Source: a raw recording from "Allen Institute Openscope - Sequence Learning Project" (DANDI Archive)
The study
Head-fixed mice on a running wheel passively watch three 2 s greyscale natural movie clips (A, B, C) while two-photon microscopy images four visual cortical areas at two depths each. Random-order sessions come before and after training on the fixed sequence A-B-C, to ask whether cortical neurons come to predict a learned sequence.

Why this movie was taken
It is one recording of many, not chosen for what it shows; a random-order session with no earlier training on record. Awake female mouse 686385, 157 days old, Cux2-CreERT2;Camk2a-tTA;Ai93, has GCaMP6f in upper-layer excitatory neurons (brighter when a cell fires). Anteromedial visual cortex (AM), 175 µm deep, 53 min into the session. Left: fluorescence, fixed contrast. Right: dF/F against each pixel's median in this clip, 0% black to +92% white; flickering speckle is noise. 142 frames over 59.25 s (about 0.42 s apart), each averaging 4 raw frames, so fast events are blurred. Pixels 1.21 µm. Motion-corrected by the authors, cropped, shrunk and smoothed. Onsets (s): A -1.2, 0.8, 6.8, 10.8, 14.8, 26.9, 30.9, 36.9, 38.9, 44.9, 56.9, 58.9; B 2.8, 4.8, 18.8, 22.9, 28.9, 32.9, 40.9, 48.9; C 12.8, 24.9, 42.9, 46.9, 50.9; grey 8.8, 16.8, 20.9, 34.9, 52.9, 54.9. Mean running speed is 0 cm/s except 1 cm/s at 30-33 s.

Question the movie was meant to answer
Which cells in this field, if any, change in brightness, when, and is there any relation to the clips, grey screen or running?

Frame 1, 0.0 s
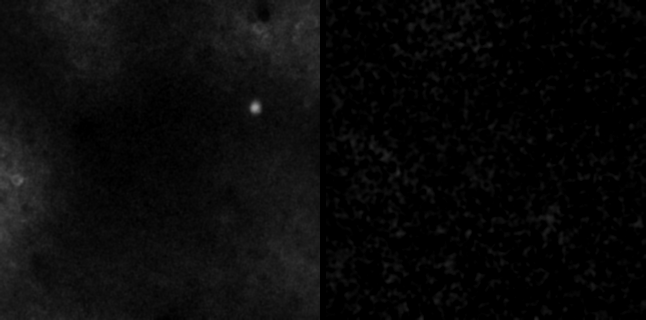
The cells that can report activity here are excitatory neurons of layer 2/3 in area AM, a higher visual area that combines input from other visual cortex with signals about movement and behavioural state. When one of them fires, calcium enters through voltage-gated channels and binds GCaMP6f, so its soma brightens within about a tenth of a second and fades over roughly a second; single spikes may be lost at this sampling. The experiment asks which neurons respond to clips A, B and C in random order, before any sequence could have been learned.

The mouse is still and clip A has been on for 1.2 s, yet no neuron is clearly active: dF/F holds only speckle, with a faint diffuse patch toward the lower right that could be neuropil or noise. Resting GCaMP outlines a few somata as rings around dark nuclei, at the left edge and near a dark round gap, probably a blood vessel, at the upper right. One compact body is already bright without rising above its own median; it may be a neuron still holding calcium or with indicator in its nucleus, or autofluorescent material, which one frame cannot separate. The dim centre probably reflects weak expression or shading by overlying vessels, so silence there is weak evidence.

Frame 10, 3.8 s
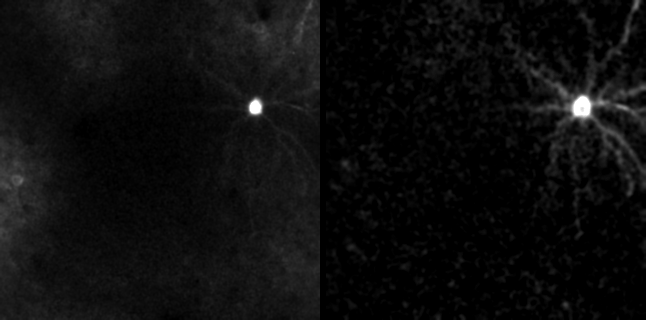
The compact bright body is a living neuron, and it has just fired strongly, probably in a burst of spikes. It stays quiet through clip A, its raw signal sliding down slowly. By 3.4 s, about 0.6 s into clip B, its soma brightens and its dendrites faintly appear. At 3.8 s most of the soma exceeds the dF/F ceiling and dendrites light up in all directions, some reaching over 100 µm. Spikes probably back-propagate from the soma and open calcium channels along the dendrites, though the sampling is too slow to show the direction.

At 3.4 s the soma centre is still dark in dF/F although its raw signal has risen, so its median must be higher still; this neuron is probably elevated for much of the clip. An indicator-filled nucleus remains possible, and such cells can be overloaded and fire abnormally.

No other soma clearly responds. The mouse is still, so running is not the trigger, but one coincidence with B cannot separate a visual response from spontaneous firing.

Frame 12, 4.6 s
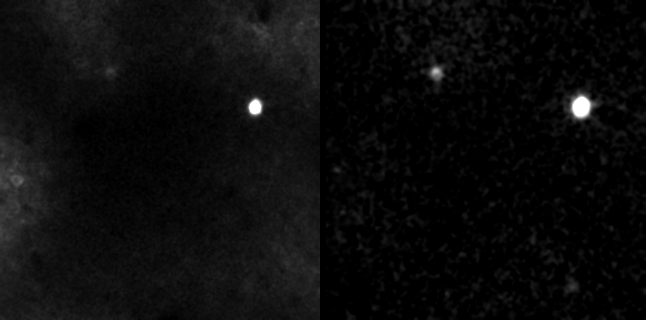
The strongly active neuron is probably ending its burst: its dendrites still carry calcium at 4.2 s, but by 4.6 s they have almost vanished, while the soma stays above the dF/F ceiling. Thin dendrites have a lot of membrane for their volume, so pumps and exchangers clear their calcium quickly; the soma clears more slowly. Clipping hides whether the soma has begun to decline.

The soma's dark centre lit up last, filling by 4.2 s. That lag fits calcium entering a nucleus that contains indicator, which strengthens that possibility without proving it. It may also explain part of the dark centre that I put down to a high median alone.

A second, smaller soma toward the upper left brightens at 4.6 s, in raw fluorescence too, so it has probably fired. It does so about 1.8 s into clip B, over a second after the first neuron. The two may follow different moments of the clip or fire independently; only repeats of B can tell.

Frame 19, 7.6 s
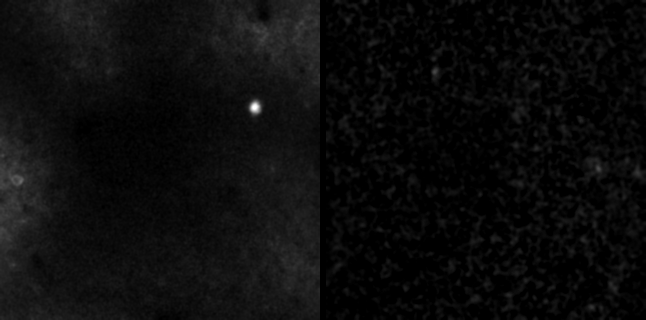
The strongly active neuron has stopped its burst and is clearing calcium. Its soma drops below the dF/F ceiling by 5.5 s and fades to about its own median by 7.6 s, with no dendritic signal returning. This decline over 2-3 s is slow for GCaMP6f, perhaps because the burst left a large calcium load. B restarted at 4.8 s, yet the neuron shows no new rise at the point where it fired before. That weakens a simple B response, though adaptation could suppress a repeat.

The smaller upper-left neuron does the opposite. Its first transient fades by 5.9 s, then it fires again, brighter, by 6.7 s, about 1.9 s into the second B, and has nearly recovered by 7.6 s during A. Its first transient came at 1.8 s, so it may follow the end of B. Two matches could still be chance, and later B presentations will test this. The mouse stays still, so running explains neither neuron.

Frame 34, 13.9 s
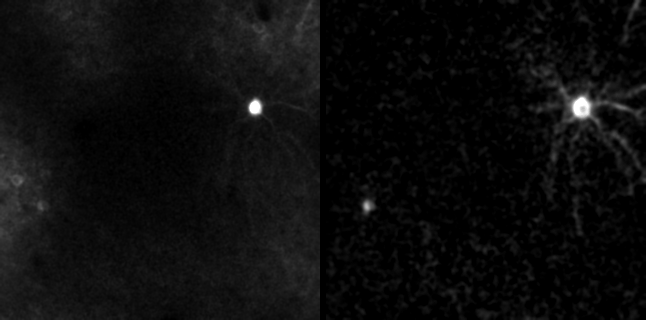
The strongly active neuron clears calcium for about five more seconds, then bursts again. Its raw soma signal keeps falling through grey and clip A until 12.6 s, so its recovery at 7.6 s was incomplete: its median lies well above rest, and dF/F hides the later decline. Such slow clearance probably reflects a heavy calcium load or slow exchange with an indicator-filled nucleus. The burst is under way by 13.4 s, 0.6 s into C, with dendrites and a rim of soma lit around a dark centre. By 13.9 s much of the soma exceeds the dF/F ceiling, and the centre still lags. Bursts during both B and C argue against simple B selectivity and leave spontaneous or abnormal firing plausible.

A third soma, toward the lower left, also brightens at 13.9 s, in raw fluorescence too. Shared timing may mean common input or chance. At 11.3-11.8 s, from about 0.5 s into A, a soma roughly 10 µm from the upper-left neuron brightens briefly. It is probably a neighbouring cell, so it does not count against the upper-left neuron's link to the end of B. The mouse remains still, so running explains none of this.

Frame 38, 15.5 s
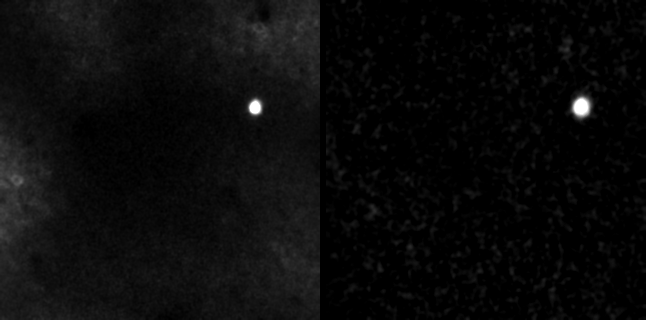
The strongly active neuron reaches the peak of its second burst and then stops firing, probably before clip C ends. Its dendrites carry more calcium at 14.3 s, about 1.5 s into C, than at 13.9 s, so spikes probably continued between the two. They have mostly faded by 14.7 s and are gone by 15.1 s, while the soma stays above the dF/F ceiling through 15.5 s, with its centre filled since 14.3 s. The first burst, during B, followed much the same course. A similar shape under different clips suggests that the cell's own excitability and calcium handling set the time course, though two bursts are few.

The lower-left soma is back to baseline by 14.3 s, so it probably fired only a few spikes. A small soma near the lower edge brightens at 14.3 s, faintly in raw fluorescence too, and is fading at 14.7 s. This is probably a weak event late in C, with no repeat yet to link it to the clip.

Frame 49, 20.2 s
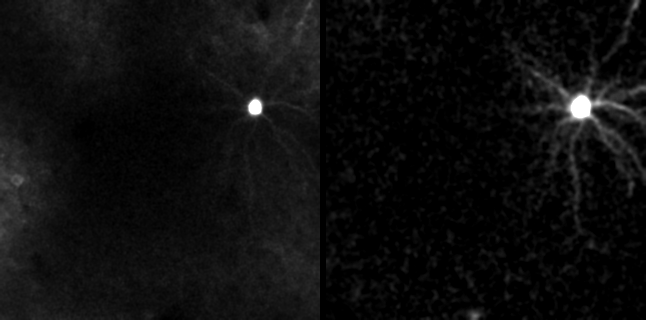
The strongly active neuron recovers from its second burst and then fires a third. Its soma falls below the dF/F ceiling by 16.4 s, during A. Its raw signal keeps dropping through grey into early B, so calcium is still being cleared. It is still silent at 19.3 s, 0.5 s into B, but by 19.7 s its dendrites light up, and by 20.2 s its soma is saturated, so the burst began roughly 0.5-0.9 s into B.

All three bursts start within about a second of a clip's onset, two in B and one in C, with none starting in A or grey. That revives a possible visual drive. The missed B at 4.8 s began while the cell was still loaded with calcium and perhaps adapted. Irregular spontaneous bursting, at intervals of about 10 and 6 s, remains possible.

A lower-right soma brightens at 16.0-16.8 s, late in A, also in raw signal, then fades, so it probably fired briefly. A neuron at the left edge fires at 19.7 s, 0.9 s into B. A curved process beyond the vessel lights up at 16.8 s, as grey begins; it also did so at 13.0 s, just after C began. A spot at the lower edge at 20.2 s lies apart from the cell seen at 14.3 s, and edge motion could mimic it. The mouse remains still.

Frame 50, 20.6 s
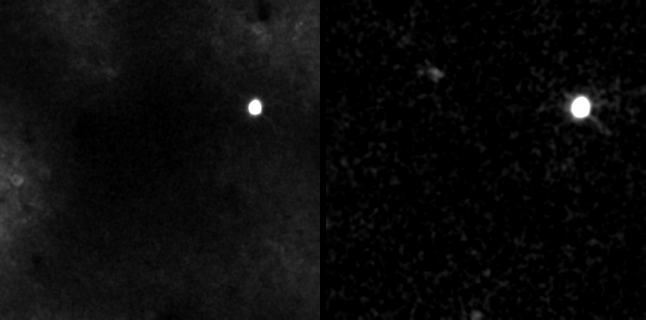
The strongly active neuron has probably stopped its third burst while clip B is still playing. Within 0.4 s calcium leaves nearly all its dendrites, while the soma stays above the dF/F ceiling. Only short stretches next to the soma keep signal, most clearly the one running toward the lower right. That fits slower clearance in thicker dendrites, which have less membrane for their volume, and perhaps calcium spreading from the loaded soma. The collapse resembles that of the first two bursts.

The upper-left neuron now brightens, with a faint counterpart in raw fluorescence, so it has probably fired weakly. This is about 1.8 s into B, close to its timing in both earlier presentations. Three matches in three strengthen a response to late B, though the weak signal and few repeats keep it unproven. The strong neuron has not fired in every B, so the two need not share a drive. The mouse remains still.

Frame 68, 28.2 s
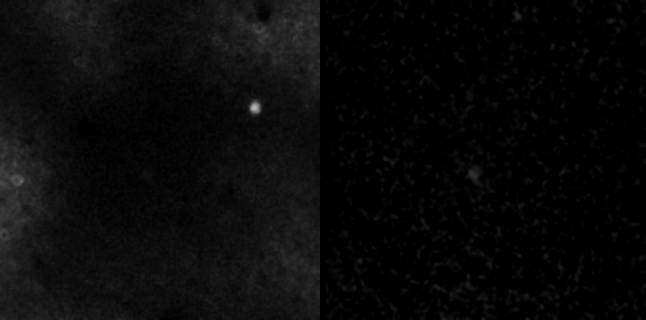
The upper-left neuron fires again late in B, which strengthens its link to that clip. It peaks at 24.8 s, 1.9 s after B began at 22.9 s, clearly in raw signal too, and fades by about 25.2 s: four matches in four presentations. About 60 µm farther up and left, a broader soma-sized patch brightens at 24.4 s, 1.5 s into B, perhaps another neuron slightly out of focus.

The strongly active neuron clears its third calcium load and mostly stays quiet, which weakens the case for a simple visual drive. Its soma is below the dF/F ceiling by 21.9 s, during grey, faint at 23.1 s and gone from dF/F by 24.4 s. Raw signal keeps falling until about 26.5 s, then jumps at 26.9 s, at the onset of A, and fades again by about 28 s. It probably fired a few spikes there, hidden in dF/F because they stayed below its high median. B at 22.9 s and C at 24.9 s evoke no burst. Irregular firing fits better, though adaptation remains possible.

A central soma brightens weakly at 28.2 s, 1.3 s into A, probably with a few spikes. The mouse stays still.

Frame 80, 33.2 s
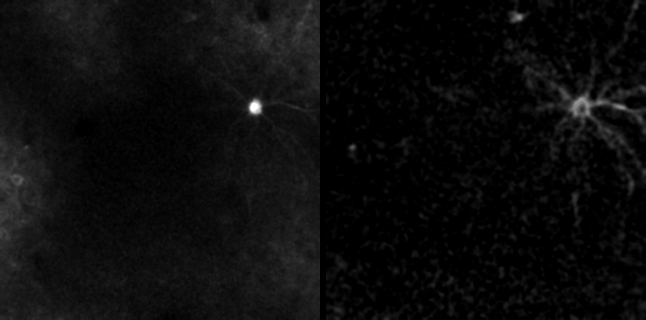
The strongly active neuron resumes bursting with a fourth burst, its first since about 20 s apart from a small event at 26.9 s. It is silent at 32.4 s, but by 33.2 s calcium fills its dendrites and a rim of soma around a still-dark centre, the early stage seen in previous bursts. Clip B began at 32.9 s, so a very fast response is possible, but spikes may have started before it. The neuron also skipped B at 28.9 s, so irregular bursting remains the better guess. Its raw soma signal fell to its lowest level yet by about 32 s, so clearance had taken many seconds.

The upper-left neuron fires clearly at 30.7-31.1 s, again from about 1.8 s into B. That makes five matches in five presentations, strengthening a late-B response. The broader patch farther up and left brightens first, at 30.3 s, 1.4 s into B, repeating its order at 24.4 s.

Slow running at 30-33 s overlaps these events and closely precedes the burst, but the cells fired earlier without it. Small lower-left spots at 29.0 s and a top-edge cell at 29.0 and 33.2 s probably also fired, too close to B onset for a confident visual link.

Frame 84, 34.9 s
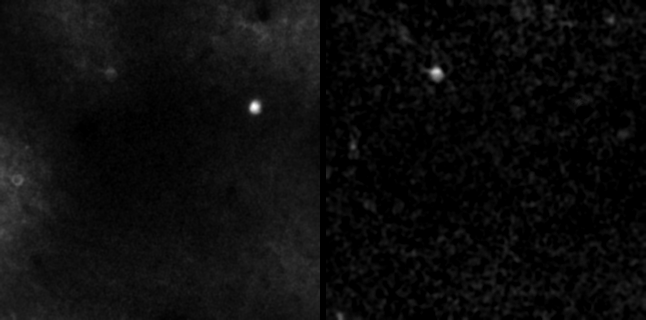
The strongly active neuron's fourth burst is smaller than the others and is over sooner. At 33.6 s its soma brightens while its dendrites already fade; by 34.0 s the dendrites are empty, and by 34.9 s the soma is back at its median, still bright in raw signal. It never shows the long saturation or fully filled centre of earlier bursts, so it probably fired fewer spikes and loaded less calcium, leaving less to clear. My idea that the cell's own properties set a similar course each time now looks too strong: burst size varies, which suits irregular firing or changing input.

The upper-left neuron fires clearly between 34.5 and 34.9 s, in raw signal too, with a hint of a process. That is 1.6-2.0 s into B, just as grey begins: six matches in six presentations. Running has stopped, which further supports a late-B response. The broader patch farther up and left again brightens first, at 34.5 s. This is the third B in which it leads by about 0.4 s, so it is probably a second late-B neuron rather than part of this one.

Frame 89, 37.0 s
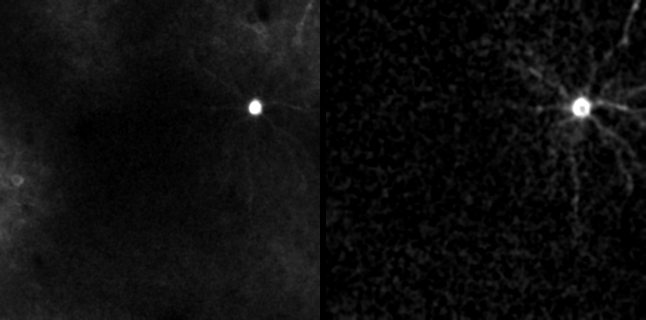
The strongly active neuron fires a fifth burst, stronger than the small fourth one about 4 s earlier. Its raw signal fell until about 36.1 s as calcium cleared. By 37.0 s the soma exceeds the dF/F ceiling around a small dark centre, and dendrites light up far across the tissue. Clip A began at 36.9 s, leaving little or no time for a visual response unless the averaged frame extends well past its label. Bursts now occur near A, B and C at variable delays, which favours irregular firing over clip selectivity. Burst size again varies. The bright process near the vessel is probably one of its dendrites, though another cell's cannot be excluded.

A different soma beside the vessel brightens at 35.3 s, peaks at 35.7 s, in raw signal too, and is gone by 36.6 s. It fires entirely during grey, so it may be spontaneous or responding to B's offset. A faint patch below the strong neuron at 36.1 s may be neuropil or an out-of-focus cell. The upper-left neuron recovers quickly; the mouse is still.

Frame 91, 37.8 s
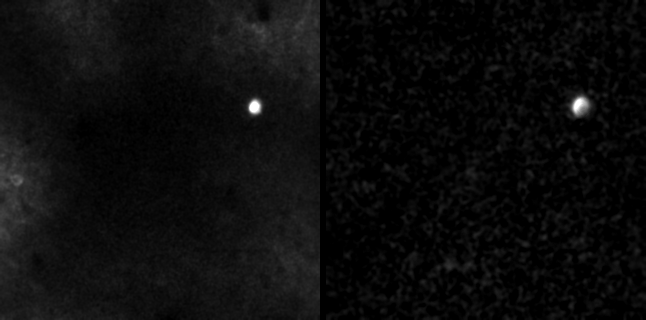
The strongly active neuron has probably already stopped its fifth burst, within the first half-second of clip A. Its dendrites lose most of their calcium between 37.0 and 37.4 s, with traces left near the soma and beside the vessel; by 37.8 s these are essentially gone. Meanwhile the soma's dark centre almost fills by 37.4 s, the same lag as before.

The soma is already dropping below the dF/F ceiling at 37.8 s, under a second after the dendrites lit up, whereas the first three bursts kept it saturated for over a second. So this burst spread widely through the dendrites but was probably brief, leaving a calcium load between those of the fourth burst and the first three. The dimmer lower-right half may be nucleus with a high median, though a slight shift of the tissue could mimic it.

No other soma clearly fires; a lower-right spot at 37.4 s is near noise. The mouse is still.

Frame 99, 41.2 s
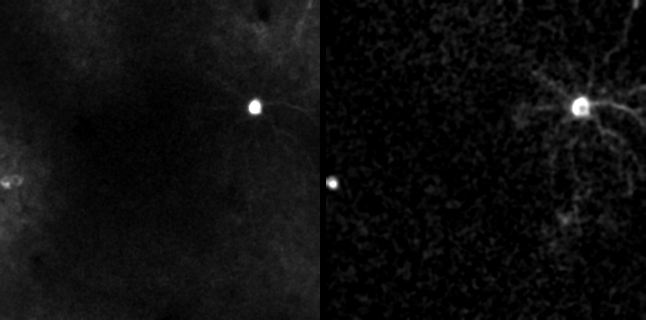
The strongly active neuron clears its fifth calcium load, then fires a sixth burst about 0.3 s into clip B. Its dF/F is gone by 39.1 s, while its raw signal falls a little longer. It stays silent through most of the second A. At 41.2 s its soma is saturated around a dark centre, and calcium fills dendrites in all directions. Four of its six bursts now begin in or very near early B, across seven B presentations. That gives some weight back to a B-related drive, although bursts in C and near A onset, and the missed B at 28.9 s, still suit irregular firing.

A different neuron, at the left edge, fires strongly first. It is already beyond the dF/F ceiling at 40.8 s, clearly brighter in raw signal, and still active at 41.2 s. It probably fired late in A, though frame averaging leaves B onset possible. A weak rise there at 38.2 s may be an earlier small event. The mouse is still, so running explains neither.

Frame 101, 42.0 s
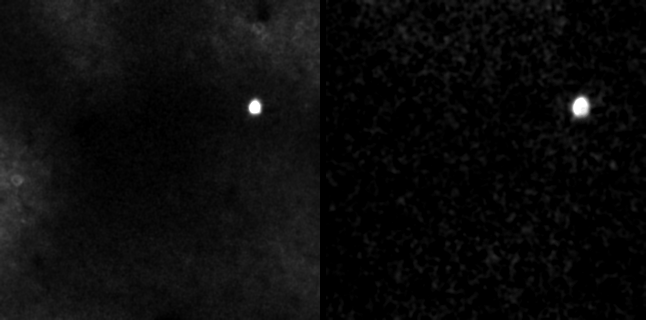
The strongly active neuron has probably stopped its sixth burst by 42.0 s, about 1.1 s into clip B. At 41.6 s its soma is filled, the thicker dendrites near it still hold calcium, and many finer, farther branches have faded. By 42.0 s essentially all dendritic signal is gone while the soma stays above the dF/F ceiling, again fitting faster clearance from thin processes. The centre fills by 41.6 s, then dims slightly on one side, probably as a nucleus with a high median begins to clear, though a small shift in focal depth could also do this.

The left-edge neuron also stops firing: it is much weaker at 41.6 s and back at baseline by 42.0 s. That one-second recovery is ordinary for GCaMP6f, so the strong neuron's slow clearance looks specific to that cell or its load. The upper-left neuron is quiet, as expected: its usual time, 1.6-2.0 s into B, has not yet come. The mouse is still.

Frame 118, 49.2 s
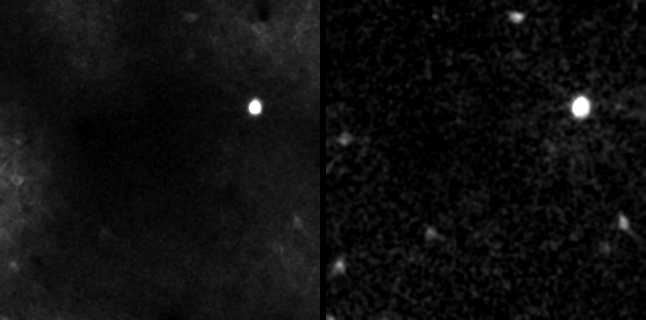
Several neurons fire nearly together around the start of clip B. The group begins just before it: a lower-right soma and one toward the lower left brighten at 48.7 s, late in C. At 49.2 s, about 0.3 s into B, somata near the top, left, lower-left, lower-middle and right edges brighten, most with raw counterparts. Diffuse signal below the strongly active neuron also rises, probably as neuropil carries shared activity. Because some cells lead B, arousal or shared input is at least as likely as a fast B response, and B at 40.9 s evoked no such group. Running is absent.

The strongly active neuron cleared its sixth load from dF/F by 44.5 s, with raw signal falling until 46.6 s. A seventh burst is under way by 47.5 s, 0.6 s into C, and its soma is fading by 48.3 s. It then fires an eighth, moderate burst with the group: soma and dendrites rise again at 48.7 s, and the soma is saturated at 49.2 s.

The upper-left neuron fired at 42.8 s, 1.9 s into B, weaker than before but the seventh match in seven; the broader patch beyond it led at 42.4 s. The soma beside the vessel fired around 44.1 s, during C.

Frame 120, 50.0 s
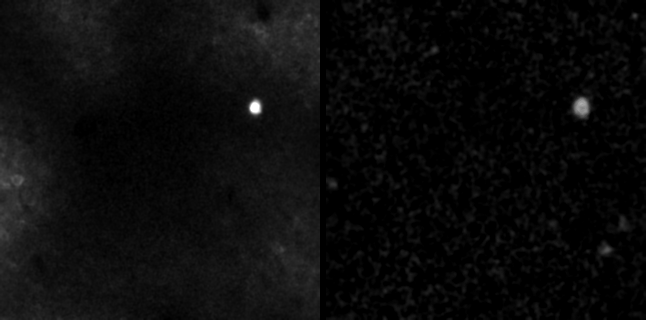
The group firing around the start of clip B is brief and staggered. The top, left, lower-left and lower-middle somata are already fading or gone by 49.6 s, so each probably fired only a few spikes. The right-edge cell stays bright at 49.6 s. The left-edge neuron active around 40.8 s brightens now, about 0.7 s into B and in raw signal too. The lower-right soma, which led the group at 48.7 s and dimmed at 49.2 s, fires a second time. All three are much weaker by 50.0 s. This sequence argues against a single tissue shift and fits shared input reaching cells at different times, or different cells following different moments of B; one event cannot separate these. The diffuse patch below the strongly active neuron also disappears by 50.0 s, consistent with brief neuropil activity.

The strongly active neuron has already stopped the moderate burst it fired with the group. Its dendrites are nearly empty at 49.6 s, and its soma is well below the dF/F ceiling by 50.0 s, a quick recovery that fits a small added load. The upper-left neuron's usual late-B time has not yet come. The mouse is still.

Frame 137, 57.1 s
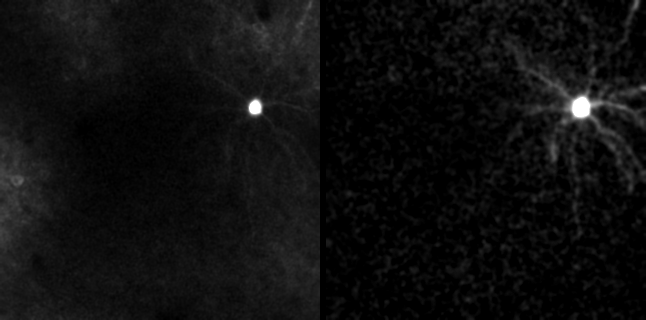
The upper-left neuron gives its strongest response yet, again late in B. It starts by 50.4 s, peaks at 50.8 s, 1.9 s after B began, and is fading by 51.3 s. That makes eight matches in eight presentations, and it rises late in no A, C or grey. Since what follows B varies, the clip itself is the likely drive.

The strongly active neuron adds a few spikes at 50.4-50.8 s, which slow its decline, and is almost back at its median by 52.5 s. Raw signal falls through grey. A ninth burst is under way by 56.7 s, with dendrites and a rim of soma lit around a dark centre; by 57.1 s, 0.2 s into A, the centre has filled. The burst began about when grey ended, too early for a clear response to A, which favours irregular firing.

The left-edge neuron brightens at 51.3 s, early in C, and at 53.3 s, in grey, so it follows no single clip. The soma beside the vessel also fires at 53.3 s, having fired in grey and C before. Near the lower edge, somata brighten weakly at 52.1-52.5 s, apart from the cell seen at 14.3 s. The mouse is still.

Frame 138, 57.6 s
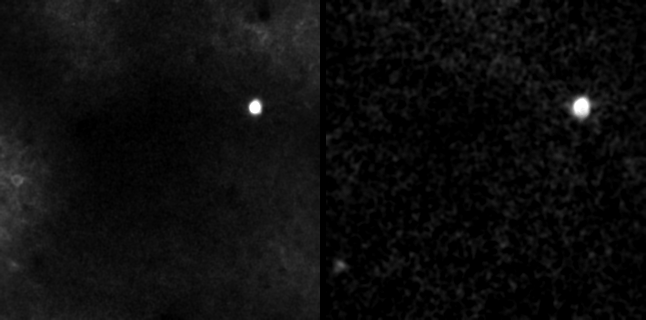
The strongly active neuron has probably stopped its ninth burst within about 0.7 s of clip A's onset. Calcium has left essentially all its dendrites since 57.1 s, with at most a faint stub beside the soma, while most of the soma stays above the dF/F ceiling. The soma's lower part is already dimming slightly, so this burst was probably short, like the fifth. Both of those bursts straddle a switch from grey to A, but the same switch at 10.8 s evoked none while the cell was still clearing calcium. A response to the end of grey is therefore possible, though irregular firing still fits better.

A small soma toward the lower left brightens at 57.6 s, with a raw counterpart, so it probably fired a few spikes. It lies where a cell joined the group early in B at 49.2 s, and apart from the cell active in C at 13.9 s. Firing in both A and B suggests it is not selective for one clip. The mouse remains still.

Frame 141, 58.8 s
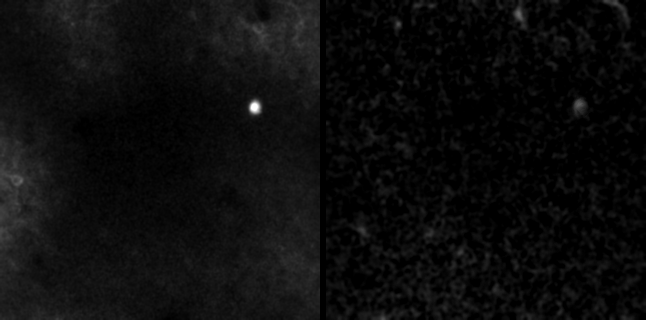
The strongly active neuron clears its ninth calcium load with no new burst. Its soma is already below the dF/F ceiling at 58.0 s, dims evenly through 58.4 s and is only faintly above its median at 58.8 s, about 2 s after its dendrites first lit up. This decline, faster than after the first three bursts, supports a short burst with a smaller load. Raw signal is still bright, so clearance is incomplete.

The lower-left soma is nearly back to baseline by 58.0 s, as expected after a few spikes. Another small lower-left soma weakly brightens at 58.4 s and fades by 58.8 s.

At 58.8 s, at the end of A, the top-edge soma brightens, at the same place as near B onset at 29.0, 33.2 and 49.2 s. It also fired at A onset at 26.9 s, so it may follow stimulus changes in general rather than B. A curved process lights up in the upper-right corner at the same moment. It did the same, with the same shape, at 13.0, 16.8 and 46.6 s, each close to a stimulus switch, so it is probably a dendrite or axon that fires repeatedly, although brief axial movement is not excluded. The mouse is still.

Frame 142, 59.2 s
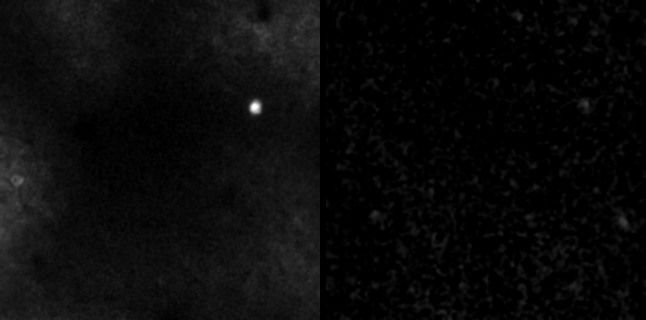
The strongly active neuron ends the clip quiet in dF/F as it clears its ninth load. Only a faint trace remains over the soma at 59.2 s, 0.3 s into a new A, and no dendrites light up. Its raw signal stays bright, so calcium is probably still above its resting level.

The top-edge soma has nearly faded, as expected after a few spikes. The curved upper-right process is gone within one frame; it has lit up several times near stimulus switches without a matching sideways shift of the tissue, so it is probably a real neurite, with axial movement still possible. A lower-right spot and a lower-left one are faint, at most a few spikes.

Overall, the upper-left neuron is a convincing clip response: it fired about 1.5-2.0 s into all eight Bs and late in no other stimulus. The fainter patch beyond it probably follows late B too. The strong neuron's nine bursts vary in size and timing, favouring irregular, possibly abnormal firing. Most other cells fire too rarely to judge, and running explains little.

